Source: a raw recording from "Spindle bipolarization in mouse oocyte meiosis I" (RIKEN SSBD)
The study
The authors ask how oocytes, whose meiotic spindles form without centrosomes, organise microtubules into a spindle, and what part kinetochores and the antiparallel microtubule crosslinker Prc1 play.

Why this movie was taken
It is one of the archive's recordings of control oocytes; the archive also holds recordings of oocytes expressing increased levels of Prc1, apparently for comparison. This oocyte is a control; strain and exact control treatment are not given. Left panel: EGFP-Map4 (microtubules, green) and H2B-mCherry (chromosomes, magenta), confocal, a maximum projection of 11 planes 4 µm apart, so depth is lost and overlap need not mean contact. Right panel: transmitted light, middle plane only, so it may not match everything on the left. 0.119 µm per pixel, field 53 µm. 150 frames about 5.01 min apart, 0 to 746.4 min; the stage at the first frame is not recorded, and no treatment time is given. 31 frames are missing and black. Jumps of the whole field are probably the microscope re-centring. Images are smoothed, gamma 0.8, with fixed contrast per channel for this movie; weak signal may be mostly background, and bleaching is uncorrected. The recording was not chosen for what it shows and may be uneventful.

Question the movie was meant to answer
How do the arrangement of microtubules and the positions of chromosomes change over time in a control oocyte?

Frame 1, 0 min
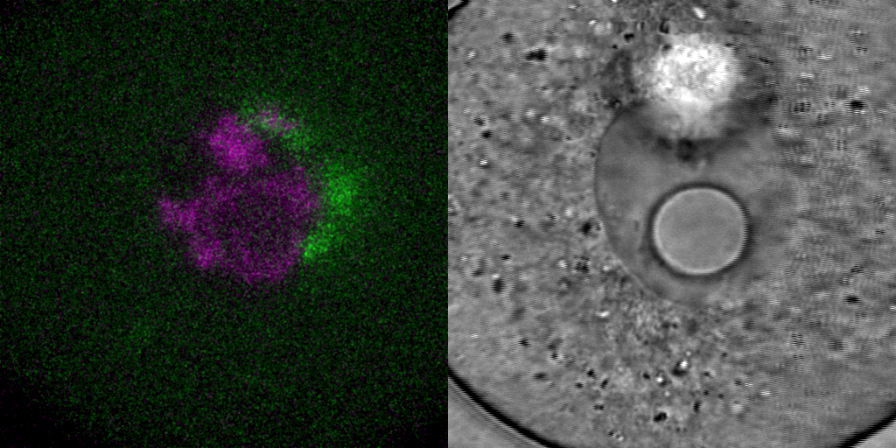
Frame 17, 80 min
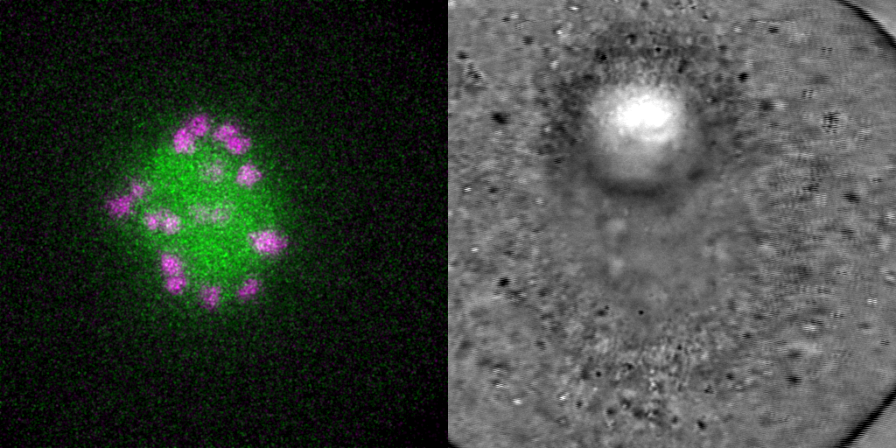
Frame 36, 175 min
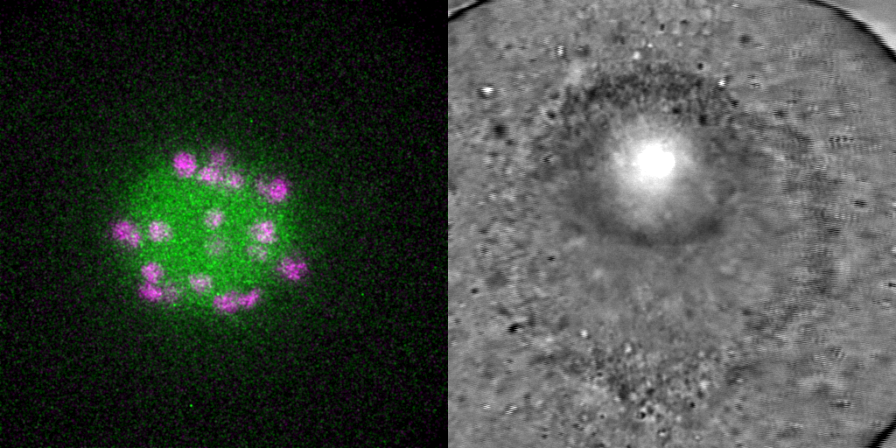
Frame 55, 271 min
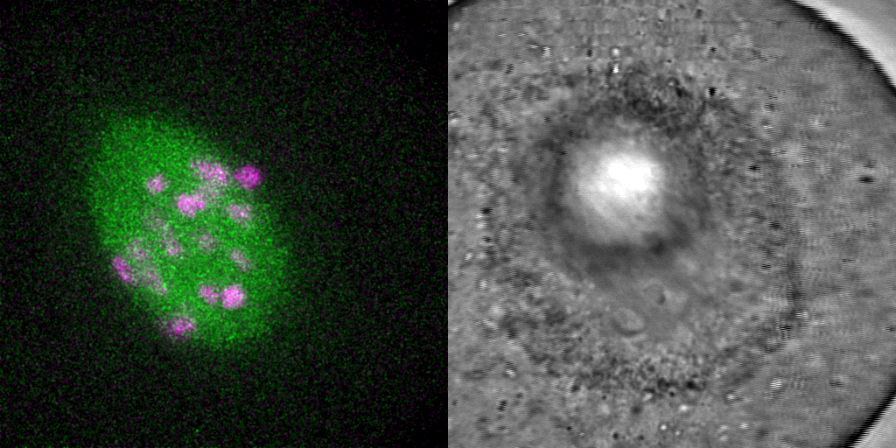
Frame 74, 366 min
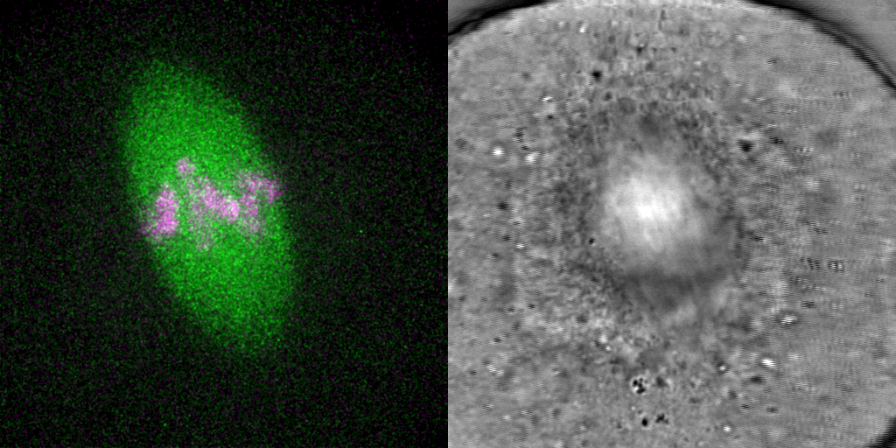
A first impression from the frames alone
One end of the future spindle is cleared of chromosomes before the ball elongates, and the other end clears later. Seen: while the Map4 mass is still nearly round (about 190-210 min), a wide sector of its rim carries few or no H2B bodies. By 255 min the mass has elongated toward that sector. At 271-276 min the chromosomes are still displaced toward the opposite end, leaving a long free cap at one end and a short one at the other. The straggler at 296 min also sits in the late-clearing half. The gap may be traceable, less clearly, to about 145 min. Inference: symmetry breaking may be sequential, one pole first, with chromosome redistribution preceding or marking the axis. This bears on whether kinetochores help choose the axis or follow microtubule sorting. Sectors above and below are hidden by projection.

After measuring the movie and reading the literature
One future spindle end loses its chromosomes first
In one mouse egg cell, seen as a flat projection, chromosomes left one end of the forming spindle roughly half an hour to an hour and a half before they left the other end, and the side that emptied first lay on the line along which the spindle first stretched.

This is one oocyte in projection. 3D tracking, a pole marker and replicate controls, which the interpretation needs, are not available.

Before a mouse oocyte has a spindle it has a round ball of microtubules with chromosomes over its surface. Do the two future ends lose their chromosomes together? In this control they do not. A chromosome-poor sector at the upper left, traceable from 80 min, is about 40° wide at 120-165 min, about 68° at 195-215, and over 100° from 240. The axis when elongation starts, 135-144°, runs through it, and the longest free cap lies at 135-145° in all even frames from 165 to 215 min. That cap grows from 1.4 to 7.6 µm between 175 and 271 min; the opposite one goes from below zero to 3.9, and they match at 301. The first cap is longer in 21 of 21 usable frames from 185 to 296 min at nine threshold pairs. The lag is 21-86 min depending on the criterion. The 296 min straggler sits in the late half.

Several results weaken a stronger claim. Random placement of twenty bodies on a sphere often gives gaps and caps this large up to 215 min. Two bodies overlie the sector at 230-245 min. A narrow gap exists at the opposite side from early on, and that end was briefly almost clear at 235 min before refilling. The ball lengthens by about 8% during the widening, so clearing overlaps early growth. The mass was also elongated at 65 min, along 109°, which resembles the later axis, 105-114°, more closely than the gap does. Projection could exaggerate the asymmetry, since depth is hidden.

Chromosomes moving along the ball surface into a belt, with elongation perpendicular to it, is established. Transient asymmetric spindles occur in control oocytes (PMC4501430), and poles differ in MTOC content early. The best reading is uneven belt formation in a transiently asymmetric spindle. The first-cleared end later enters the polar body, a one-in-two match, and Map4 is not denser there.

Whether chromosomes choose the axis or follow microtubule sorting is untested. The raised-Prc1 movie has no round stage. The source passages read measure spindle shape, not the order of clearing. What remains new is only the end-by-end timing in one oocyte.

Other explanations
1. Chance arrangement plus projection, about 25%. The null makes gap and cap sizes up to 215 min unremarkable, and a gap centre within about 10° of the axis has a rough chance of 10% (inference, n=1). Depth-hidden sectors, or rolling of the ball in depth, could make one end look emptier. Against: persistence, steady widening and threshold-independence, though successive frames are not independent.
2. The mass grows preferentially toward one side, leaving chromosomes behind, about 10%. For: distance from chromosome centroid to the edge on that side goes from 10.8 to 12.2 µm (175-215 min), the other side staying at 9.2-9.9. Against: it was already 11.4 at 165 min, and flanking bodies move away. May act together with the belt.
3. The bright refractile droplet touching the ball excludes chromosomes or tilts the axis, about 3%. It lies above the ball, where rim chromosomes are present, not in the gap.
4. Threshold or display artefact, about 2%. Nine threshold pairs keep the order and direction.
5. Earlier cue: the final axis resembles the earliest elongation of the mass at 65-90 min, so the gap need not be what marks the axis. Not separable here.
6. Chromosome redistribution chooses the axis: not testable; a hidden microtubule or MTOC asymmetry could cause both.

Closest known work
- Nearest: PMC4501430 (opened, passages): mouse oocytes; asymmetric spindles seen transiently at bipolarization even in controls and quickly equilibrated; chromosomes begin to congress into a belt about 2 h after NEBD. Same: a transient asymmetric stage and a belt. Differs: asymmetry is scored from pole, microtubule and MTOC signals. Left as new: only the timing of chromosome clearing at each end, in one oocyte.
- PMC12457643 (opened, passages): sorting within the spherical spindle lets chromosomes congress along its surface to the rim of the future equator (prometaphase belt), then elongation; cites Kitajima 2011, not opened. Same: clearing before elongation. Differs: no one-end-first order in the passages read.
- PMC5797964 (opened, passages): the ball elongates perpendicular to the belt. Same: axis relation. Differs: no order of ends.
- PMC6063951 (opened, passages): poles differ in MTOC density 1-2 h after NEBD; migration goes toward the richer pole. Same: early pole asymmetry. Differs: clearing not examined in the passages read.
- PMC12214816 (opened, passages): chromosome kymographs along the spindle axis with MPS1 inhibition; no end-by-end order in the passages read.

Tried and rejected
- A denser Map4 mass at the first-cleared end: not found.
- H2B-to-Map4 centroid offset as the main measure: at most 1.8 µm along the axis in the main movie and noisy early.
- Gap or cap size alone as evidence: not unusual under random-sphere nulls.
- A single 60-70 min lag from terminal-quarter H2B: dropped, because the second end dips to 0.06 at 235 min before rising; replaced by the 21-86 min range over criteria.
- Raised-Prc1 movie as a repeat: no round stage.
- Final axis as the predicted axis: gap and axis differ by about 30-35°.
- Searches on symmetry breaking, sequential poles, unipolar intermediates and late-aligning chromosomes gave no report of end-by-end clearing.

